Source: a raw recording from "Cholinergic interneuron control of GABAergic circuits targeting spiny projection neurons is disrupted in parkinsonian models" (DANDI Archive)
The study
The authors ask how striatal cholinergic interneurons, which release acetylcholine, act on GABAergic interneurons that regulate spiny projection neurons, and compare healthy mice with mouse models of Parkinson's disease.

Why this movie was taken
It is one of many repeated trials imaging electrically evoked acetylcholine release in control and model mice, not chosen for what it shows. This is a model mouse (male C57BL/6; keyword dopamine depletion), mouse 1, slice 1, field 3, trial 3, in a 280 µm sagittal live slice. Any drug present is not stated here. Two-photon imaging shows GRAB-ACh3.0, a membrane sensor that brightens on binding extracellular acetylcholine. Left: fluorescence, fixed contrast. Right: dF/F against the 3 s before the pulse, black -20%, white +150%. One electrical pulse is logged at 4.95 s, from a bipolar electrode outside the field. The clip is 240 frames, 0 to 12.28 s (about 0.05 s each), the early part of 1774 raw frames. The disc is 50 µm across; black corners and central dot are unscanned. Frames are smoothed in time (1-2-1 over three) and space, so onset is slightly blurred; flicker is photon noise. Motion and bleaching are uncorrected. No structures are labelled.

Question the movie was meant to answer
Does the sensor signal change around the pulse in this field, and if so when, where, how much and for how long?

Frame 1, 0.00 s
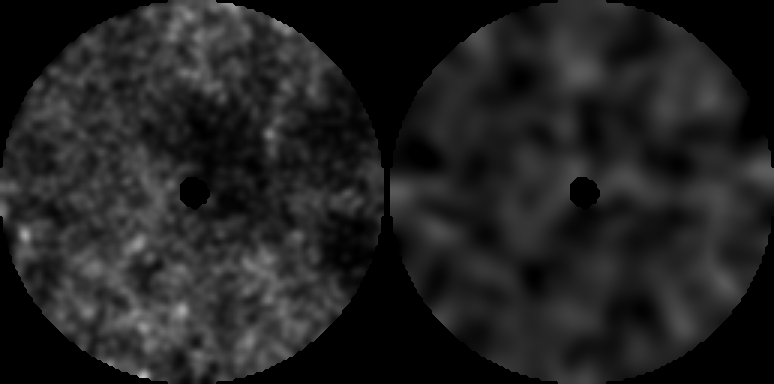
The tissue is striatal neuropil kept alive in a slice, where the axons of a few cholinergic interneurons branch densely among spiny projection neurons and GABAergic interneurons. These interneurons typically fire on their own, and acetylcholine from their varicosities acts on nicotinic and muscarinic receptors until acetylcholinesterase breaks it down, usually within a fraction of a second. In dopamine-depleted striatum, dopamine's restraint on cholinergic cells through D2 receptors is expected to be weakened, although one trial without a control cannot show that.

GRAB-ACh3.0, built on a muscarinic receptor scaffold, sits in the plasma membrane and reports acetylcholine reaching the cell surface. The mottled fluorescence fits sensor spread over fine, tangled processes too small to resolve. Dimmer zones roughly 10 µm across, beside the scan centre and toward one edge, are probably cell bodies or fibre bundles with little sensor membrane.

The slice is now unstimulated, almost 5 s before the pulse. The dF/F map holds only weak, scattered patches near zero, which photon noise can explain, so no release event is evident. Ongoing tonic acetylcholine could still be present, because dF/F hides any steady level. The pulse will test how much acetylcholine these axons release, and how far and how long it spreads.

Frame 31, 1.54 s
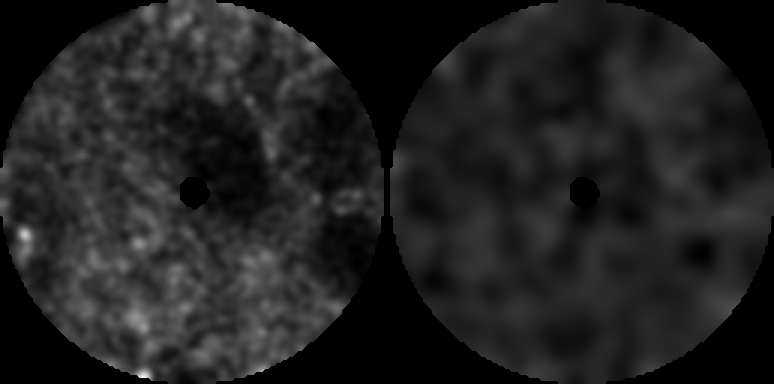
The cholinergic axons produced no detectable acetylcholine transient in these 1.5 s: the dF/F patches changed place from frame to frame, and the stronger ones at the start did not persist, which supports photon noise. The field as a whole starts about 4-5% above its reference level and sinks to about 2-3%. The reference is the 3 s before the pulse, which starts only at about 1.95 s, so this is a slow loss of resting fluorescence. Other fields recorded the same way begin with a similar loss, so bleaching or settling under the laser is likelier than a fall in acetylcholine tone.

This does not mean the interneurons are silent. In slices they often fire a few times per second, and unsynchronised release from scattered varicosities could be too small or brief to rise above the noise, or could hold a steady level that dF/F removes.

The dim zones keep their positions, so they are structural. The one beside the scan centre, about 15 µm long with a thin brighter border on one side, is probably a cell body whose interior lacks membrane sensor, bordered by labelled membrane or a neighbouring process.

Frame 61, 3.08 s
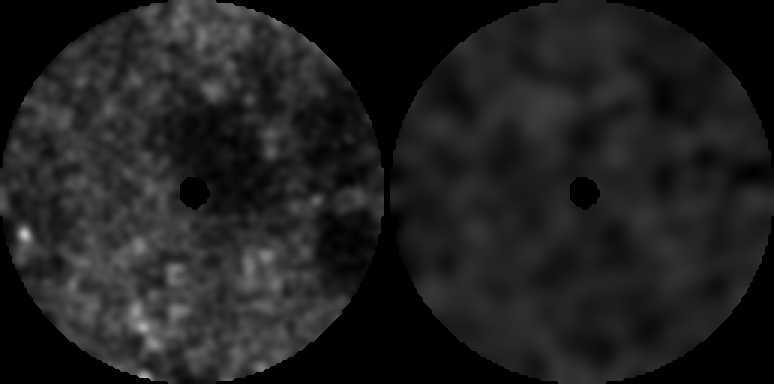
The resting slice still shows no acetylcholine transient: dF/F stays close to zero across the field, and its faint patches appear and vanish in different places. The sensor's own kinetics support noise. In other fields recorded the same way, GRAB-ACh3.0 dims after evoked release with a time constant of about 0.2-0.25 s. A real local release large enough to see should therefore fade in place over several frames, rather than be replaced by an unrelated pattern. Smaller spontaneous events, or a steady tone, remain possible.

Since about 1.95 s the frames belong to the reference period, so their average is zero by construction and only changes within it are informative. None stands out.

The tissue also holds its position. A small ring, about 4 µm wide, recurs between the two dim zones near one edge; it is probably a process cut across, with sensor in its membrane and a dimmer interior.

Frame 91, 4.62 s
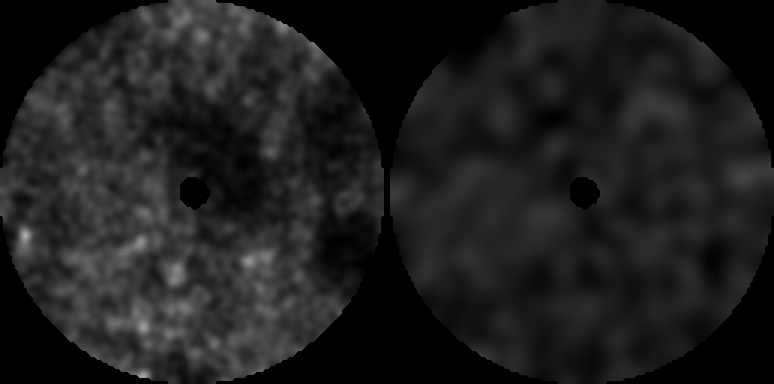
The cholinergic axons still show no detectable change in acetylcholine output up to 4.62 s, about a third of a second before the pulse. dF/F stays near zero, and no rise stays in place or spreads. A dark spot a few micrometres wide beside the central dim zone at 4.37 s is gone a quarter of a second later. A pause in cholinergic firing would probably lower acetylcholine over a wider area, and the sensor would follow slowly, so noise on a weak baseline explains this spot better.

The dim zones, the bright border and the small ring keep their places, so tissue movement is unlikely to imitate release when the pulse comes. Any response will therefore start from a stable resting level, though that level may include tonic acetylcholine. The pulse should fire many axons nearly together, which could make release visible where scattered spontaneous release was not.

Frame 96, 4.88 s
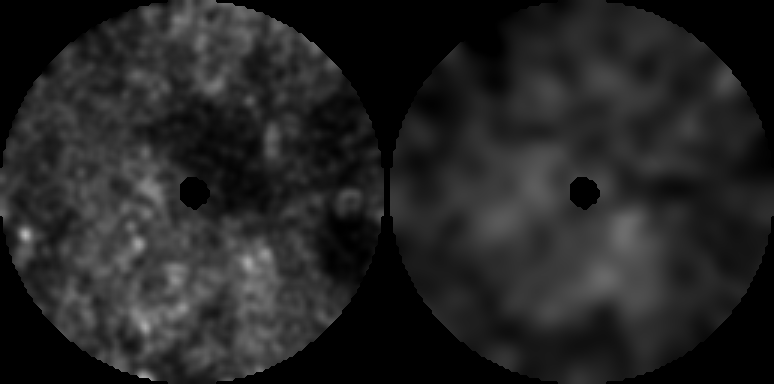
Acetylcholine is probably starting to reach the sensor in a patch of neuropil. After dF/F stayed near zero through 4.83 s, a connected rise appears at 4.88 s over roughly the central 25-30 µm, mostly about 20%, with hot spots near 40-50%. It is much broader and stronger than the earlier flicker, and the raw fluorescence brightens slightly in the same neuropil.

The rise precedes the logged pulse by 0.07 s, but the time smoothing mixes in the next frame, which could include the pulse. Evoked release is therefore likelier than a spontaneous burst, though this frame cannot exclude one. The pulse would fire many cholinergic axons together, and release probably occurs at scattered varicosities.

The central dim zone and most of the rim respond little. A soma with little sensor would explain the first; if the scan spirals, sampling time could shape the second, so this patch is not yet a map of release.

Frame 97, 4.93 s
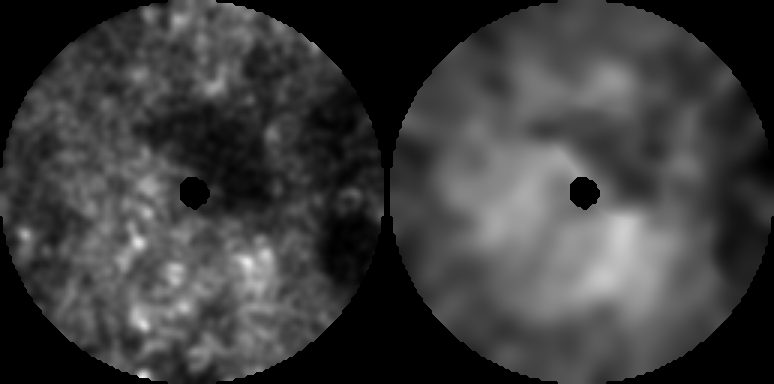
Acetylcholine is now binding sensor across much of the neuropil, almost certainly in response to the pulse, which probably fired many cholinergic axons together. The rise seen at 4.88 s did not vanish like noise: within one frame the same central region climbed to roughly 60-90%, and its two strongest spots persisted at about 110-120%. The raw fluorescence brightened in the same neuropil, so the rise is not just division by a weak baseline. Other fields recorded with the same pulse time brighten at this same moment, to within a frame, which makes a spontaneous burst very unlikely.

The hot spots may lie near clusters of active varicosities, but uneven sensor or resting fluorescence could produce them too. The central dim zone stays low with a sharp border, supporting a soma with little sensor membrane.

The rim is only now reaching about 20-30%, roughly where the centre stood one frame earlier. This is probably not acetylcholine spreading outward. Other fields, in control and model mice alike, show the same centre-before-rim order at the same moment, as expected if each scan samples the rim before the pulse and the centre after it.

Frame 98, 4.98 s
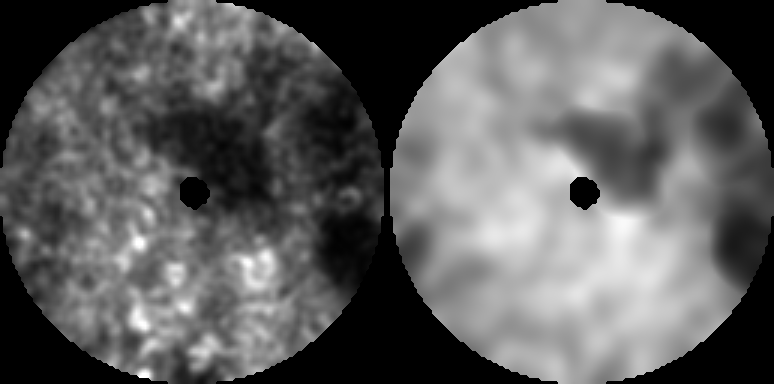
Acetylcholine has now reached sensor throughout the field's neuropil, so release was widespread rather than confined to the first patch. The central neuropil climbed to about 100-135%, and much of the rim jumped from 20-30% to roughly 80-100% in one frame. Acetylcholine would probably need a few tenths of a second to diffuse 20 µm, even without breakdown by acetylcholinesterase. The outward front therefore fits scan timing plus local release from many varicosities better than spread from a central source.

The earlier hot spots stand out less because neighbouring neuropil has caught up, which suggests many overlapping sources whose acetylcholine merges between them.

The dim zones stay low: about 30% in the central one and near zero in the lower zone at the edge. Their sharp borders fit cell bodies or fibre bundles, where little responsive sensor membrane contributes to a background that does not change. Low dF/F there does not show that acetylcholine is absent from their surfaces.

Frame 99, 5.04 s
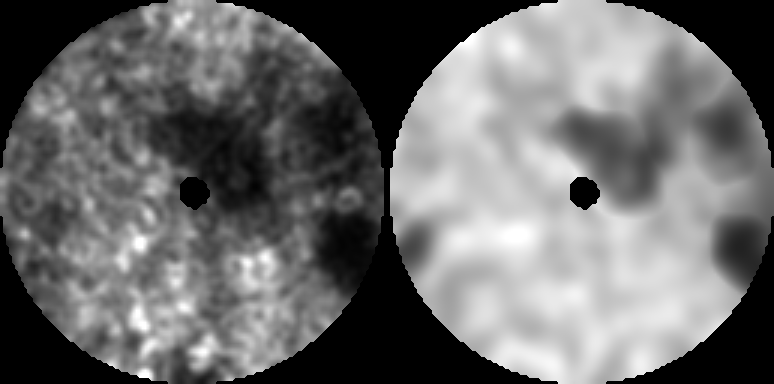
The acetylcholine response is levelling off in the centre while the outer neuropil catches up. Central neuropil holds at about 110-130%, and its brightest spot, just beside the central dim zone, has eased. Much of the rim has risen from roughly 80-100% to 110-125%, so the field is nearly even. This fits near-simultaneous release from many varicosities, with the rim's delay due to scan timing, better than a travelling wave.

The latest riser is neuropil between the two dim zones near the edge, including around the small ring, which goes from about 40% to 80%. Sparser release sites or more unresponsive background could both explain its lag.

Time smoothing can make a flat top from a peak only one frame wide, so the level central signal does not show that sensor binding and unbinding are in balance, or that the sensor is saturated. Release itself was probably over within milliseconds, and acetylcholinesterase may already be clearing transmitter. The dim zones remain low with sharp borders, as expected for structures containing little sensor.

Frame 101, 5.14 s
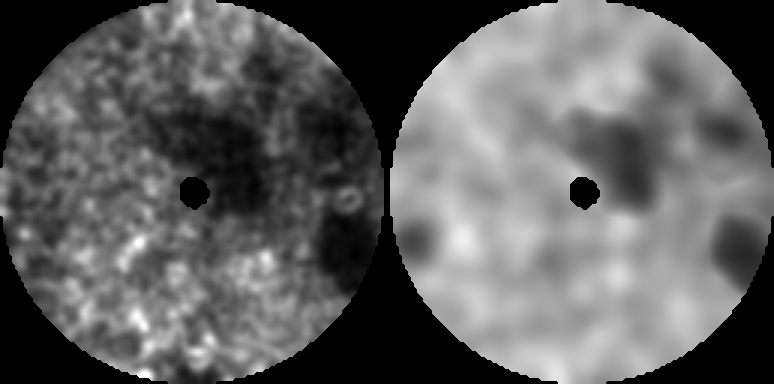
Acetylcholine is now leaving the sensor faster than it binds, so the response has passed its peak, about 0.1 s after the logged pulse. Central neuropil eased to roughly 100% at 5.09 s and about 85-95% at 5.14 s. Much of the rim fell with it, and raw fluorescence dimmed slightly. This near-uniform fall fits breakdown by acetylcholinesterase throughout the neuropil, with little renewed release, better than acetylcholine draining away from one source. Bleaching is unlikely, because the pre-pulse signal lost only a few percent over seconds under the same scanning.

The early turnover also argues against heavy, prolonged sensor saturation, which would hold a plateau. Transmitter itself may be clearing faster still, because the sensor's unbinding sets a limit on how quickly it can dim.

Neuropil around the small ring peaked one frame later than the rest, near 90% at 5.09 s, and has eased to about 75%, so it now falls with its surroundings from a lower peak. A few spots stay near 120-130%, possibly from stronger local release, but noise or uneven resting fluorescence could explain them. The dim zones stay low and in place, so movement does not explain the fall.

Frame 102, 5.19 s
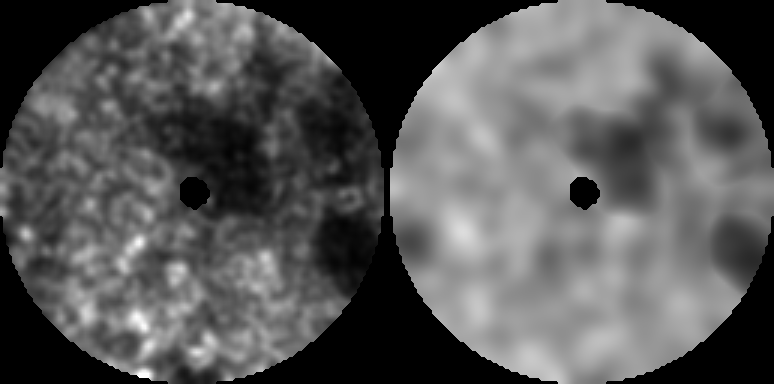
Acetylcholine keeps coming off the sensor, so the decay is continuing without a visible second release. Most neuropil fell from about 80-100% to 70-90% in one frame, in the centre and along the rim alike. This again fits local breakdown by acetylcholinesterase, with diffusion helping over short distances. From the peak, the signal has lost a little over a quarter in 0.15 s, and the latest steps suggest a time constant near 0.4 s. Other fields recorded the same way dim at about 0.2-0.25 s, so the sensor can let go faster than this. Here acetylcholine itself may be lingering, from a larger release or slower clearance.

One spot a few micrometres wide near the edge persists at about 115-125%, so it is more than flicker, but stronger release or low resting fluorescence could explain it. Beside it, a small patch stays near 25-30% although it contains a bright raw spot. That spot may hold internal sensor or autofluorescent material, so not every weak responder is simply a dim soma.

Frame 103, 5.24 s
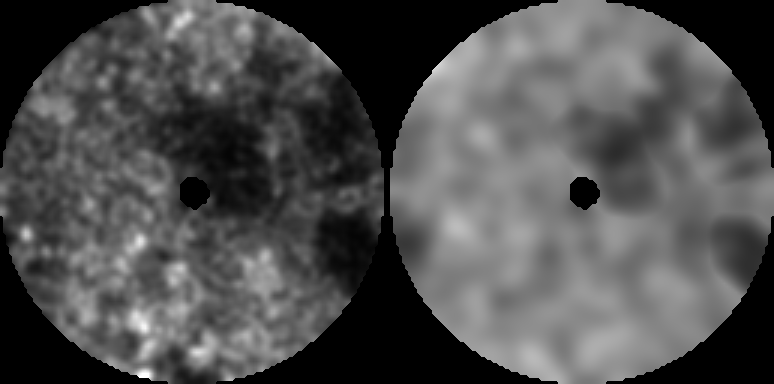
Acetylcholine is still coming off the sensor, with no sign of renewed release: most neuropil fell from about 75-85% to 60-75% in one frame, in the centre and along the rim together. The signal is now roughly 40% below its peak after 0.2 s, which keeps the apparent time constant near 0.4 s, assuming it is heading back to zero. Because the same sensor dims faster in other fields, unbinding alone probably does not set this slope; free acetylcholine is probably still rebinding while acetylcholinesterase removes it.

The persistent hot spot near the edge is fading too, from about 115-125% to 90-105%, close to the same fraction as its surroundings. Continuing release there would have slowed its fall, so that spot more likely has a larger response amplitude, from stronger initial release or lower resting fluorescence, with similar clearance. The weak patch beside it and the dim zones stay low and in place, which again argues against movement as the cause.

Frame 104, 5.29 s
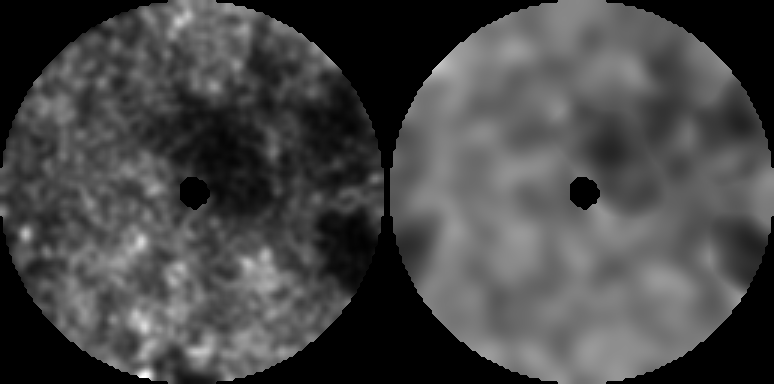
Acetylcholine is still coming off the sensor across the field. Most neuropil has eased from about 60-75% to 50-65%, roughly half its peak a quarter of a second later, so the apparent time constant stays near 0.4 s. The centre and rim are falling together, with no patch rising as a second wave of release would require. Acetylcholinesterase acting throughout the tissue, alongside short-range diffusion, explains this best; the sensor follows with some delay of its own.

The hot spot near the edge dropped from about 90-105% to 75-80%. Since 5.14 s it has lost about 45%, against just under 40% in its surroundings, and it still reads about 1.3 times the field. That small difference is within flicker, so the spot continues to look like a place of larger response rather than one with different clearance. Stronger local release or lower resting fluorescence could make it larger. The weak patch beside it and the dim zones keep their places, so tissue movement is an unlikely cause.

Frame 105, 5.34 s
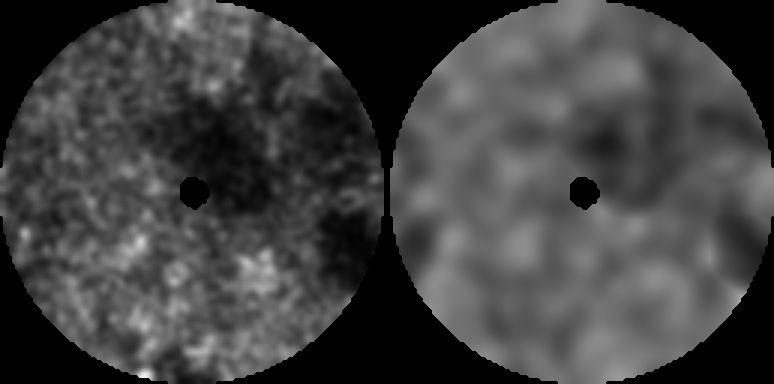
Acetylcholine is still coming off the sensor, and no second release is visible. Most neuropil has eased from about 50-65% to 40-55%, in the centre and along the rim, leaving a little over 40% of the peak after 0.3 s. That keeps the apparent time constant at roughly 0.35-0.4 s, as expected if acetylcholinesterase is clearing transmitter throughout the tissue while the sensor follows.

A patch about 5 µm wide in the neuropil below the scan centre holds near 70% while some of its neighbours drop to about 40-45%. The same neuropil was among the brightest at the peak, at about 150%, and it has kept roughly 1.3-1.4 times the field average since. It is therefore falling in step with its surroundings from a larger response, rather than clearing slowly or releasing again. Stronger local release or a smaller share of unresponsive background could set its amplitude.

The darkest part of the central dim zone is now close to zero, down from about 30-40% earlier. Its small response therefore probably came from sparse sensor membrane or light from adjacent neuropil, and it is fading along with the rest.

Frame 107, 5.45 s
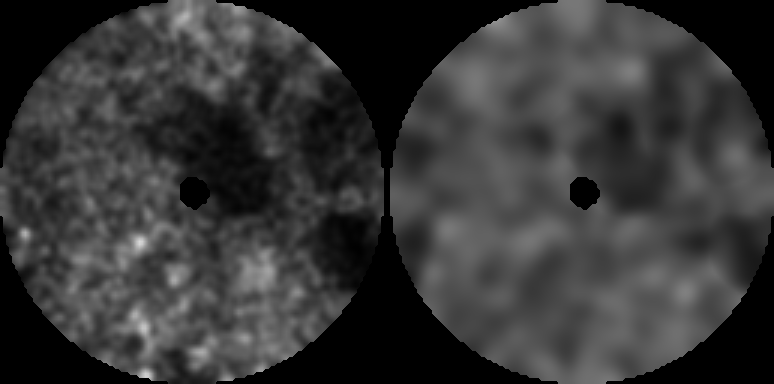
Acetylcholine is still coming off the sensor, with no sign of renewed release. Most neuropil has eased from about 40-55% to 27-40%, in the centre and along the rim. Roughly 30% of the peak remains after 0.4 s, an apparent time constant near 0.35 s. The steps are getting smaller as the signal falls, as expected when the loss is proportional to the sensor still occupied. Acetylcholinesterase has probably already removed much of the evoked transmitter, though dF/F cannot measure free acetylcholine directly.

The patch that stood near 70% in the neuropil below the scan centre has faded to about 50% and looks different in shape, but it still reads about 1.3-1.5 times the field, as it did at the peak. It keeps falling in proportion to its surroundings, so it supports a larger local response and gives no evidence of lingering release or slow clearance; its changing outline is probably noise.

The darkest spot in the central dim zone has shifted by a few micrometres, so its near-zero reading at 5.34 s was probably partly noise; the zone as a whole stays low.

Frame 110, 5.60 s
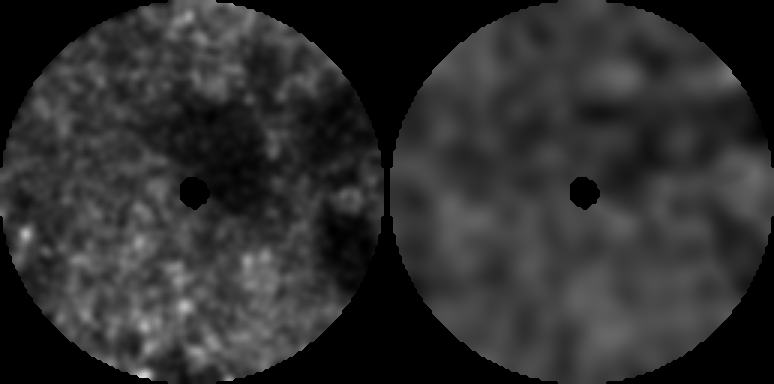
Acetylcholine is still coming off the sensor, and the response is now in its tail. Most neuropil has fallen from about 27-40% to 15-30%, leaving roughly a fifth of the peak after 0.55 s. That still fits an apparent time constant near 0.35 s and a return toward the pre-pulse level, with no second release. The same sensor returns further in this time in other fields, so some transmitter is probably still being cleared by acetylcholinesterase, and what remains is not just sensor unbinding.

The patch below the scan centre has nearly merged into its surroundings, so it gives no support for lingering release there. Two other patches last through the interval at about 30-50%: one in neuropil bordering the central dim zone, and one around the small ring, which was also the last area to rise. Slower exchange of acetylcholine there is possible, but uneven resting fluorescence could also leave them higher. The dim zones, near zero in places, are now harder to tell from neuropil in dF/F as the response shrinks toward the noise.

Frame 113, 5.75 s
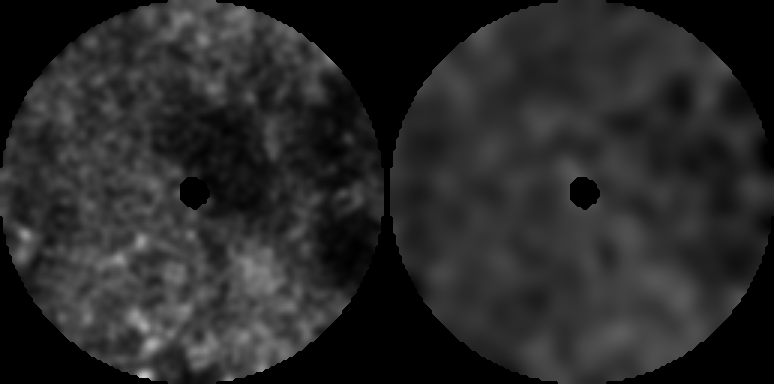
Acetylcholine is still coming off the sensor, and the response is close to its pre-pulse level with no second release. Most neuropil has eased from about 15-30% to 10-20%, leaving roughly an eighth of the peak about 0.7 s after it. One time constant near 0.35 s still describes the fall to this point. That is slower than the 0.2-0.25 s seen in other fields with the same sensor, so acetylcholine probably lingers here a little longer, from a larger release, slower breakdown by acetylcholinesterase, or both. Binding that stays near the sensor's upper range could also stretch the decay.

The two patches at 30-50%, around the small ring and bordering the central dim zone, had faded into their surroundings by 5.75 s. The ring's patch fell from about 30% to zero within 0.1 s, faster than sensor can release acetylcholine, so it at least was probably noise. Neuropil below the scan centre stays slightly higher, near 25-30% in places, but this is hardly above the flicker.

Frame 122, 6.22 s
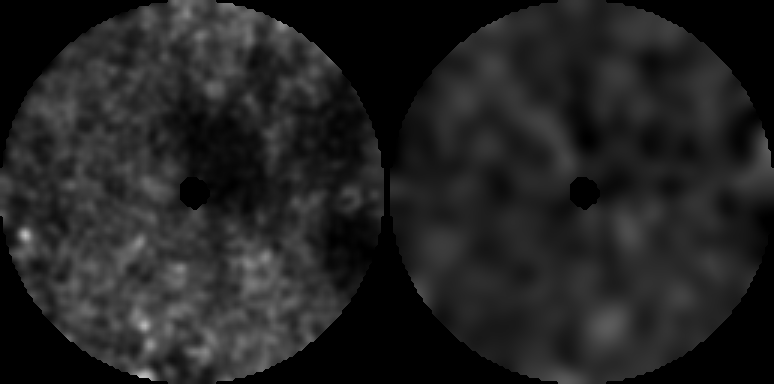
The acetylcholine response is nearly over: the neuropil has eased from about 14% to 6% on average, about 1.2 s after the peak. The fall has slowed. A single time constant near 0.35 s predicts about 8% at 5.96 s and 4% at 6.17 s, but the field reads about 10% and 7%, so a small slow tail is emerging, with a time constant nearer 0.6 s. Residual acetylcholine leaving the tissue slowly, or a little scattered late release, could produce it; a drift of a percent or two could exaggerate it.

The clearest local departure is neuropil touching the lower border of the central dim zone, one of the first places to brighten. It reaches about 50% at 5.86-5.91 s, averages about 37% over 5.81-5.96 s when the field is near 12%, and is still near 20-25% at 6.01-6.22 s. That is larger and longer than any chance patch before the pulse, and it fades over several tenths of a second, as sensor should. A small late release, or slow clearance beside the soma, is therefore possible, though one trial cannot confirm it. Spots near 40% at the rim and in the lower neuropil at 6.17-6.22 s are brief so far. The structural landmarks hold their places, so movement does not explain the tail.

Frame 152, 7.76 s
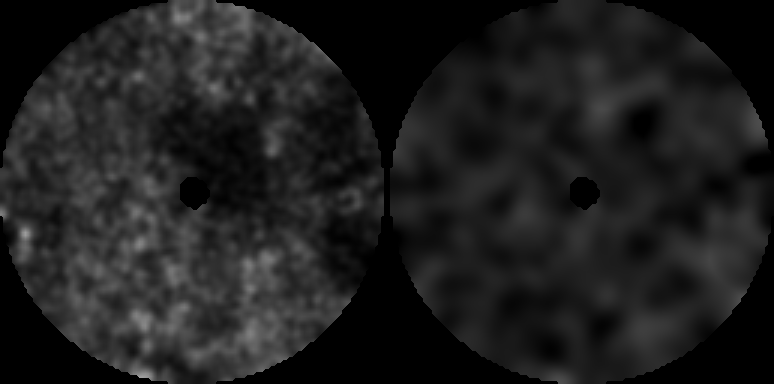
The acetylcholine response ends here, after a small tail. The neuropil stayed about 4-6% above its reference up to 6.73 s, where a single time constant near 0.35 s would leave only about 1%, then settled at about zero from 6.9 s to 7.76 s. The tail covers the whole field, so it probably reflects the last acetylcholine leaving the tissue, or weak late release spread across many varicosities. Its final drop, within 0.2 s, is abrupt for this sensor, and the resting level itself wanders by 1-2%, so its exact shape should not be trusted. After it, release and breakdown are back at their pre-pulse balance, which may include tonic acetylcholine.

Neuropil bordering the central dim zone still averaged about 13% at 6.3-6.7 s, against 5% elsewhere, and then fell near zero. The 40% spots at the rim and in the lower neuropil were gone by 6.47 s, which supports noise rather than local release. A dark spot above the central dim zone at 7.24 s faded at 7.50 s and reappeared nearby at 7.76 s, so noise on a weak resting signal is likelier than a local fall in acetylcholine.

Cholinergic interneurons can pause after stimulation, but the field shows no clear, sustained drop below baseline. A small dip could be hidden by flicker, and slight bleaching could imitate one.

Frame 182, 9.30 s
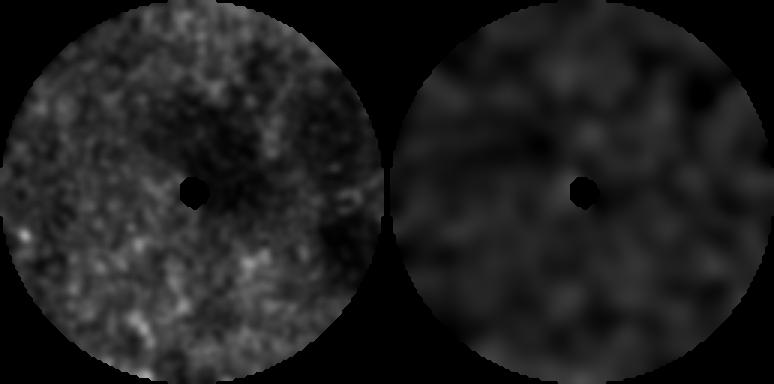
The cholinergic axons stay at their pre-pulse balance: 2.8 to 4.3 s after the pulse, sensor fluorescence averages about zero dF/F across the field, with no second release and no sustained dip. Any pause or rebound in interneuron firing was therefore too small or too scattered to register here. It also means that the single pulse left no detectable lasting change in acetylcholine tone, and that net bleaching is slight, although small opposing changes could cancel.

The strongest candidate for a local event is neuropil touching the scan centre, which reads roughly 40-50% at 8.53 and 8.79 s. Its peak shifts around the unscanned dot and is gone by 9.04 s, so noise at the edge of the scan is likelier than spontaneous release, though a small release is not excluded. Dark spots over the dim zones also change place, as expected where resting fluorescence is low. The dim zones and small ring hold their positions, so the tissue remains stable.

